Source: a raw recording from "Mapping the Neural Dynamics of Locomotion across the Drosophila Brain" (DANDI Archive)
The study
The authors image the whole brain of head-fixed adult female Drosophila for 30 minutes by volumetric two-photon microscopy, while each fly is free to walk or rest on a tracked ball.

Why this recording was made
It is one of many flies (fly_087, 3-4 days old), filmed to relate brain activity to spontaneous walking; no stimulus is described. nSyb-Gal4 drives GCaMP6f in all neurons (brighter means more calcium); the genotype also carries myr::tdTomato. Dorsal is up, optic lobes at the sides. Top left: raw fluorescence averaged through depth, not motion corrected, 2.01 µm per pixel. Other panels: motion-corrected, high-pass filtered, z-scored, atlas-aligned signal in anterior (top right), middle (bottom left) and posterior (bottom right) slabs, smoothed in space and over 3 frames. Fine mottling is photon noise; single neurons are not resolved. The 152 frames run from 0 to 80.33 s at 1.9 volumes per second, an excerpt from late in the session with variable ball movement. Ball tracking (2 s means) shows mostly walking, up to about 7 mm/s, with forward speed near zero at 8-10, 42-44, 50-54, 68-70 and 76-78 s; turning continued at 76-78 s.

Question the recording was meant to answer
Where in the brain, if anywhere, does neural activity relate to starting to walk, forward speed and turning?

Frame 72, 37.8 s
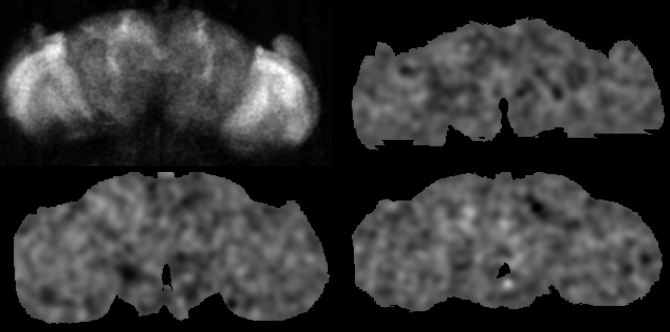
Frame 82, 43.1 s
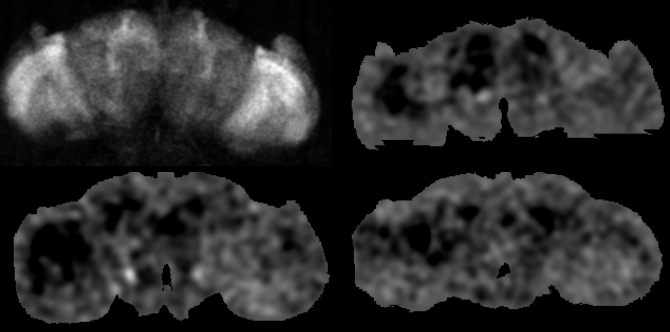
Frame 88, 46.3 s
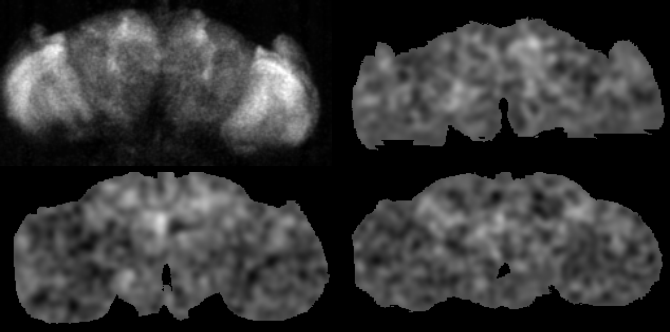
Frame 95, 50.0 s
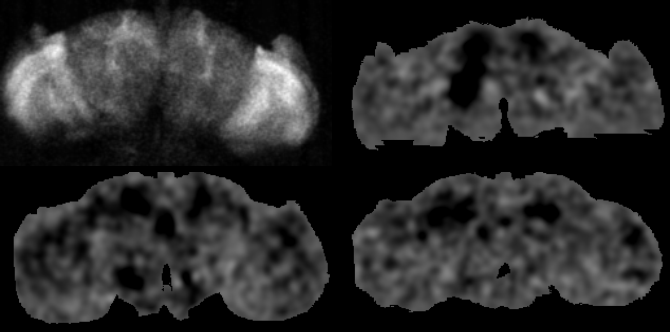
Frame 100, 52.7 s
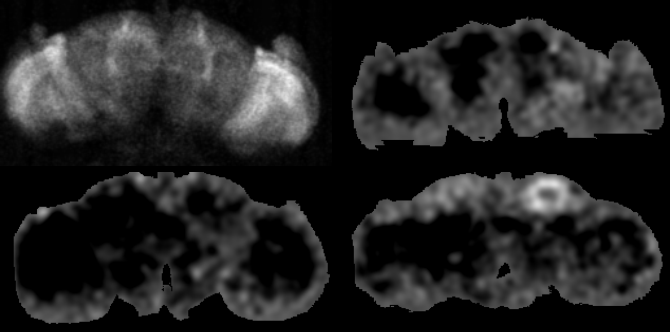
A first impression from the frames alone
One peri-oesophageal site flips between the strongest local low and the strongest local high around stops and restarts. Seen: the low at 41.0 s (walking) and the high at 43.1 s (stopping) lie at nearly the same place. That place is also low at 13.3, 27.1-29.8 and 50.0 s and high at 9.0, 45.8, 70.8 and 73.4 s. The notes treat these as separate patches, and the 50 s low was taken as evidence against a stop signal. Read as one structure, it is suppressed during walking or late slowing and released once the fly is paused or restarting, which is opposite in phase to most of the brain. Inference: it could hold antennal-mechanosensory, postural, grooming, proboscis or halt-related circuits. The flip is within 2 s at 41-43 s, while the brain stays within about 0.3 µm in the image plane. A bright spot touching the low at 41.0 s could also mean two adjacent sites, or a small depth shift.

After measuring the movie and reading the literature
Crossed pairs of spots beside the fly's gullet
Beside the gullet of all six flies, the outer spot on each side brightens with the inner spot of the opposite side; this does not follow stopping, and whether it follows left or right turning could not be tested.

What could not be tested comes first: the files hold only unsigned turning in 2 s means, with no tdTomato, face video or atlas labels. Any function given to this site is inference.

The reader saw one place beside the oesophagus go from very dark to very bright around a stop and read it as released at rest. The flip is real: z -0.12 at 41.0 s, +0.11 at 42.6 s, +0.18 at 45.2 s at a fixed place. The link to stopping is not. In the same fly the site is bright in several walking periods and clipped dark through the 50-54 s stop. Over five flies, 19 of 54 side-stops rise, where control places give a median of 29; the same method finds the slab mean falling at 27 of 27 stops. A restart rise in 37 of 58 is borderline.

The site differs from most of the slab in its sidedness. Its left-minus-right swing is at the 92nd percentile or above in 6 of 6 flies. The bright patch touching the low at 41.0 s is a second, inner site. After removing the slab mean, each outer site goes with the inner site of the opposite side in 12 of 12 pairs over 6 flies (mean r 0.29; 2.6% of 195 controls as high). With its own neighbour it is negative in 9 of 12, while all 195 controls averaged higher because of smoothing. The opposition of differences survives removal of clipped frames in 6 of 6, weakly in fly_094.

In-plane motion correlates at most 0.25 with the imbalance, and raw, unregistered images show both spots in 4 of 6 flies. Depth movement was not measured. Averaging many planes may merge structures in each spot.

A crossed, lateralised pair in ventral brain suggests steering. Turn-direction-selective components near here are published (PMC10168698; PMC6395010), and silkmoth flip-flop neurons receive in one lateral accessory lobe and send to the other. The evidence here is weak: imbalance against unsigned turning gives mean r 0.085, p 0.10, negative in 2 of 6 flies, and left-right antiphase is clear only in fly_097. Lateral touch or wind input remains possible.

I had thought the imbalance is held at rest. Against control places it is not, in 5 of 6 flies, and I withdraw it.

The source abstract reports angular-velocity clusters; the paper could not be opened. What may be new is the crossed pairing only.

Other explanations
Halt, release, grooming or posture signal at stops (about 0.1): 19 of 54 rises, below the control median of 29. Grooming and proboscis movement untested.
Lateralised touch, wind or leg input (about 0.2): fits place and sidedness; untested.
Residual motion or depth shift (about 0.1): in-plane shifts correlate 0.25 or less in size with the imbalance (the highest are -0.25 in fly_094 and 0.24 in fly_101), and it would not predict the same crossed pairs in six flies. Depth shift was not measured.
Averaging: each panel averages many planes, so 'outer' and 'inner' may each mix structures; the imbalance is partly shared with the posterior slab (r 0.23-0.46 in 5 flies, -0.05 in fly_101) and the anterior one (0.02-0.49). Smoothing makes neighbours positive, so it works against the same-side opposition.
Noise or clipping (under 0.05): matching paired spots of opposite sign appear in the raw panel in 4 of 6 flies (087, 094, 097, 101); in 089 and 098 one side only matched.

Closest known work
PMC10168698 (opened in passages, including the turning section), nearest: mirrored components more active for one turning direction, including LAL-PS, IPS-Y and PPM2-LAL-wedge. Same: paired, lateralised, ventral brain, repeatable over flies. Differs: signed turning measured; no crossed outer-inner pair described in the passages read.
PMC6395010 (opened in part): antisymmetric ventral patterns for left and right turns in all flies; also lateralised up/down switches in one nodulus.
PMC12279373 (opened in passages): left-right difference in DNa02 predicts steering, with see-saw inhibition; single cells.
PMC4917559 (opened in passages): in the silkmoth, a flip-flop descending neuron with fine dendrites in one LAL and output in the opposite LAL, an anatomical precedent for crossed coupling.
PMC12778575 (opened, few passages): steering descending neurons, no imaging passage found.
PMC11446846 (halting): seen in search only, not opened.
Left as possibly new: the crossed outer-inner pairing in bulk calcium, in 6 of 6 flies, subject to the unread source paper.

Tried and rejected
Stop-linked low-then-high: 19 of 54, controls 29. Imbalance held at rest, claimed in my first draft: dropped. Relative to movement, the imbalance at rest is 0.68-0.93 in 5 of 6 flies, at the 13th-43rd percentile of controls; only fly_087 is high (1.37), from 3 rest bins and partly clipped, and its autocorrelation is near zero by about 3 s. Left-right antiphase as a rule: clear in 1 of 6. Imbalance as turning readout: p 0.10; dropping fly_087 gives 0.02 but was chosen after seeing the data. Nodulus-like pair: sign differs between flies. Outer-inner opposition on the same side: positive in 3 of 12 (fly_098 both, fly_101 one).

